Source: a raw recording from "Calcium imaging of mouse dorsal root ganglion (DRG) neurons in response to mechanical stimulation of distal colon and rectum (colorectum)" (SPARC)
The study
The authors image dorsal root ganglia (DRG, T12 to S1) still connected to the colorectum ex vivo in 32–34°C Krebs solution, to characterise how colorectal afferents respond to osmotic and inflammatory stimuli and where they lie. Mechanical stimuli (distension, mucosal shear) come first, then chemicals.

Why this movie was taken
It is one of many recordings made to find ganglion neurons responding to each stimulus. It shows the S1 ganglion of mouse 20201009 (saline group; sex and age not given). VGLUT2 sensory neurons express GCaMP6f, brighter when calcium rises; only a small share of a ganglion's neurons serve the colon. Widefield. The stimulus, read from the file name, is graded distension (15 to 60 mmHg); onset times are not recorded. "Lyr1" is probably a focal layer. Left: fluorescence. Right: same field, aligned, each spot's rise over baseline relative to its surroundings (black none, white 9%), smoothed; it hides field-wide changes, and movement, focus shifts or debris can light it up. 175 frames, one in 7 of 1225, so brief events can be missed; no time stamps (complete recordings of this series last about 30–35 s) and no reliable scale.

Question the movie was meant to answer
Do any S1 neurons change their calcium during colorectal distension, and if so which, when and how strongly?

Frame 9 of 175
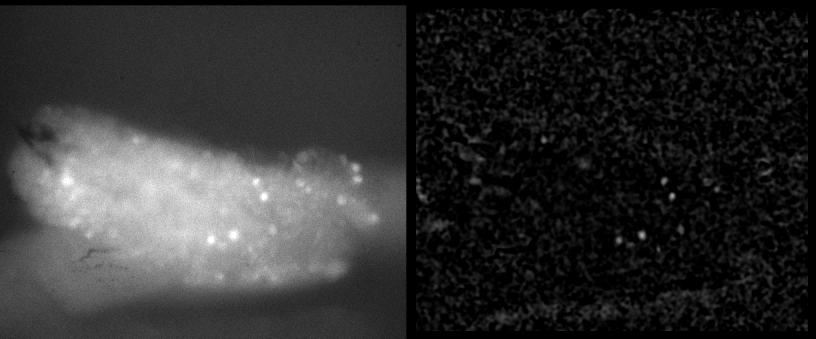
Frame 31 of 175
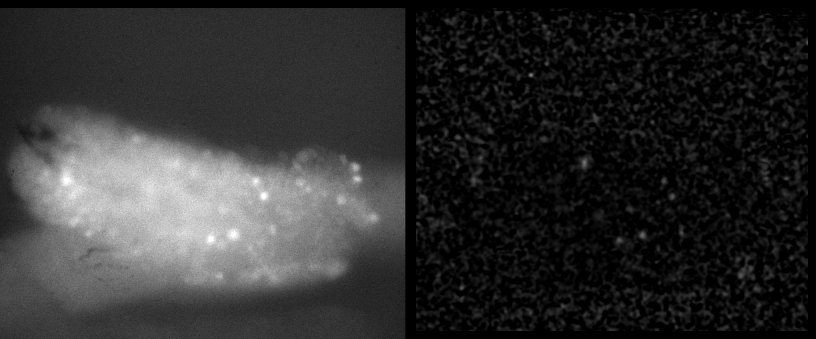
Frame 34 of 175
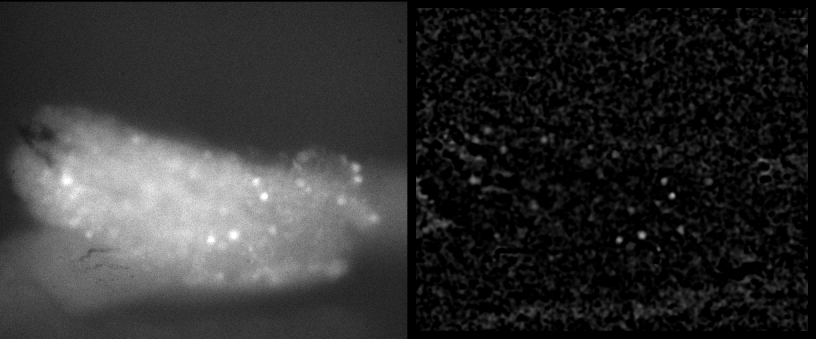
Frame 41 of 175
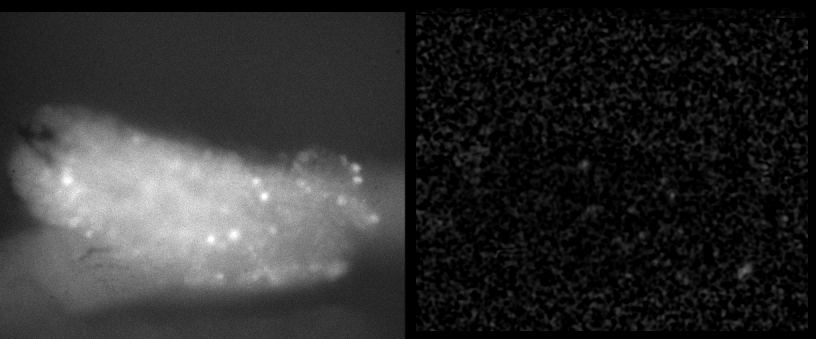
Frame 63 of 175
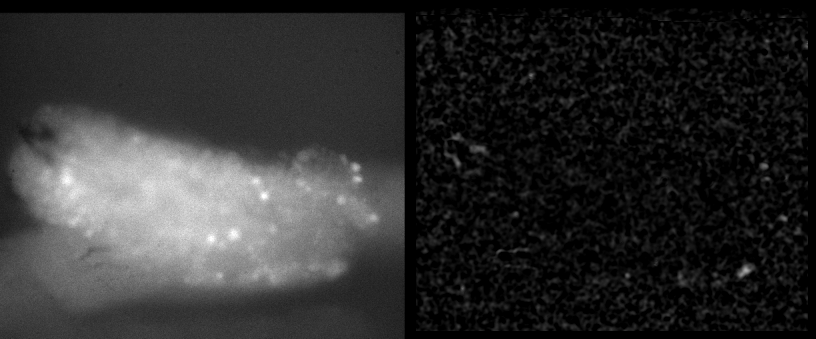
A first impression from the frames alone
Graded distension is written into ganglion position and tilt, giving a built-in stimulus record. The ganglion shifts four times and returns each time. Each hold lasts about 25 frames with about 8 frames of rest between, and each shift is larger than the last (about 1 : 1.5 : 2 : 3 in the notes). Mid-ganglion somata blur into rings as the lower corner and narrow end sharpen, so the movement includes tilt. The timing and grading fit the 15, 30, 45 and 60 mmHg steps, although onset times were not recorded. Inference: wall stretch pulls on the nerve. This gives a missing stimulus clock. It also creates a stimulus-locked artefact that could be scored as 'responding' neurons, because focus-driven brightening follows pressure just as a graded afferent would. Displacement does not double with the second step, so it may reflect tissue compliance and not pressure alone.

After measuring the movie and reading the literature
Gut inflation shifts and defocuses the nerve ganglion
At each of four gut-inflation steps this one ganglion shifted farther sideways and partly out of focus, so 34 of 149 measured spots dimmed and 8 brightened in step with the movement; focus explains the dimming well, but for the few brightening spots nerve activity cannot be fully excluded.

What cannot be tested comes first: there is no pressure log and no recording with the nerve cut, so distension as the cause and nerve tension as the route are inferred.

This S1 ganglion moves four times. The deposited frames are already aligned, and the black border keeps the shift: holds at frames 8-32, 41-64, 73-97, 106-130 with steps of 7.6, 11.9, 14.2 and 22.4 px, 1 : 1.57 : 1.87 : 2.96. The first reader's numbers are right. The resting position creeps by 5.6 px and relaxes slowly.

It also leaves focus. Mid-ganglion sharpness falls to 0.91, 0.86, 0.79 and 0.65 of neighbouring rests; the lower edge rises to 1.20 and the narrow end to 1.11. Of 149 spots, 34 dim and 8 brighten with the shift; none follow a clock rolled by half a period in a second ROI set.

The second focal layer separates focus from calcium, in part. Cracks that are not cells blur in Lyr1 (0.65) and sharpen in Lyr2 (1.37). With each step Lyr2 comes to resemble resting Lyr1 (0.852 to 0.921) and distended Lyr1 resembles resting Lyr2 less (0.738). Each spot's change in Lyr2 is predicted by its resting contrast difference between planes (Spearman 0.86, 144 spots). Tissue therefore moves along the optical axis. Tilt is not needed.

Against a simple account: the predictor is weak in Lyr1 (0.16), all 7 brightening Lyr1 spots measurable in both layers also brighten in Lyr2, and only 9 of 34 dimming spots rise strongly there. The brighteners fall nearly as fast as the shift, faster than expected for calcium, but calcium is not excluded for each.

The clock repeats in two other ganglia and is absent in two of two shear movies. Grading varies: 0.1, 2.0, 4.1, 9.4 px in one, saturating in another. Neither shows widespread locked spots (1 of 97 and 3 of 109). So timing generalises here; the focus artefact is shown in one ganglion only.

The nearest paper, the source (PMC7991386), reports, plots by caption and corrects in-plane motion, and warns of false signals. I found no axial motion in the passages read. Axial artefacts of both signs are known from cortex. What is left as new is modest: one ganglion in which pressure steps also change focus, exposed by the paired plane. Whether any published cell count was affected is untested.

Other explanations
1. Graded calcium. For: the 7 brightening Lyr1 spots brighten in both layers. Against: cracks and edges change too; 34 spots dim; Lyr2 change is predicted by resting plane difference (Spearman 0.86, n=144). After hold 4 the brightening spots keep 0.31 then 0.12 of their rise at frames 131-132, close to the shift (0.14, 0.09), where the paper's single-spike transients last about 1.3 s, about 6 kept frames (conversion inferred). Probability that calcium dominates all clock-locked changes 0.04; that it contributes to at least one brightening spot 0.3.
2. Pure axial shift of a curved or sloping ganglion, without tilt. Sufficient for all that is seen. Mid-ganglion matches Lyr2 best at step 2, other regions at step 4, hinting at uneven motion, but mid resting matches vary 0.83-0.88. Probability 0.6.
3. Stage jump, refocusing or registration fault. Against: four graded timed holds with creep; same period in other mice; absent in 2 of 2 shear movies.
4. Illumination gradient moved by alignment. It may contribute to regional mean changes of up to about 4% and to the few random tissue points that lock (11 of 300); it does not reverse local sharpness between layers.
5. Gut muscle contraction. May shape the creep; the fixed period fits valves. Not separable without a pressure log.
6. Excerpting and processing. One frame in 7 cannot make 25-frame holds, but limits lag to about one kept frame. Measurements used the left panel, not the derived right panel. The border itself is a product of alignment, but the specks moving with it show real displacement relative to the optics.

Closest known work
Nearest: PMC7991386 (opened): same laboratory, preparation and stimulus; reports, plots and corrects in-plane shift in distension. Left as new: the axial, focus part, shown in 1 ganglion, and the use of the second focal plane to expose it.
PMC7318612 (opened by search terms): z-motion during running makes some synapses seem to brighten and others to dim, corrected from a reference volume. Same artefact kind; differs in tissue (cortex), two-photon, cause.
PMC6513768 (opened by search terms): earlier paper from the group; optical recording requires DRG translation of no more than a few microns; focal planes 50 um apart; no distension-locked defocus in the passages returned.
PMC9518861 (opened, abstract-level passages): motion mimics neural signals; second colour channel corrects it.
PMC11017743 (opened by search terms): DRG imaging; movement artefacts, e.g. breathing, not always removable; not stimulus-locked.
One search for displacement used as a stimulus readout found nothing close.

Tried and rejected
Counting every clock-locked spot as a responder: rejected; non-cellular cracks behave the same way.
Sign reversal between layers as a general veto: rejected. Of 19 strongly locked in both layers 9 reverse and 10 agree, and 0 of 7 brightening Lyr1 spots reverse.
Deciding whether Lyr1 and Lyr2 are one trial: fast mean fluctuations share nothing (|r| at most about 0.1) and edges differ by 0-0.9 frame, Lyr2 mostly earlier; the paper's statement of simultaneous planes is the only basis. If they were separate trials the plane comparison still holds for a repeated stimulus.
The Lyr2-to-Lyr1 match in a check used the wrong shift direction and was discarded; corrected in a check.
Pixels to microns: not done, scale unreliable.
Only 175 of 1225 frames were available.

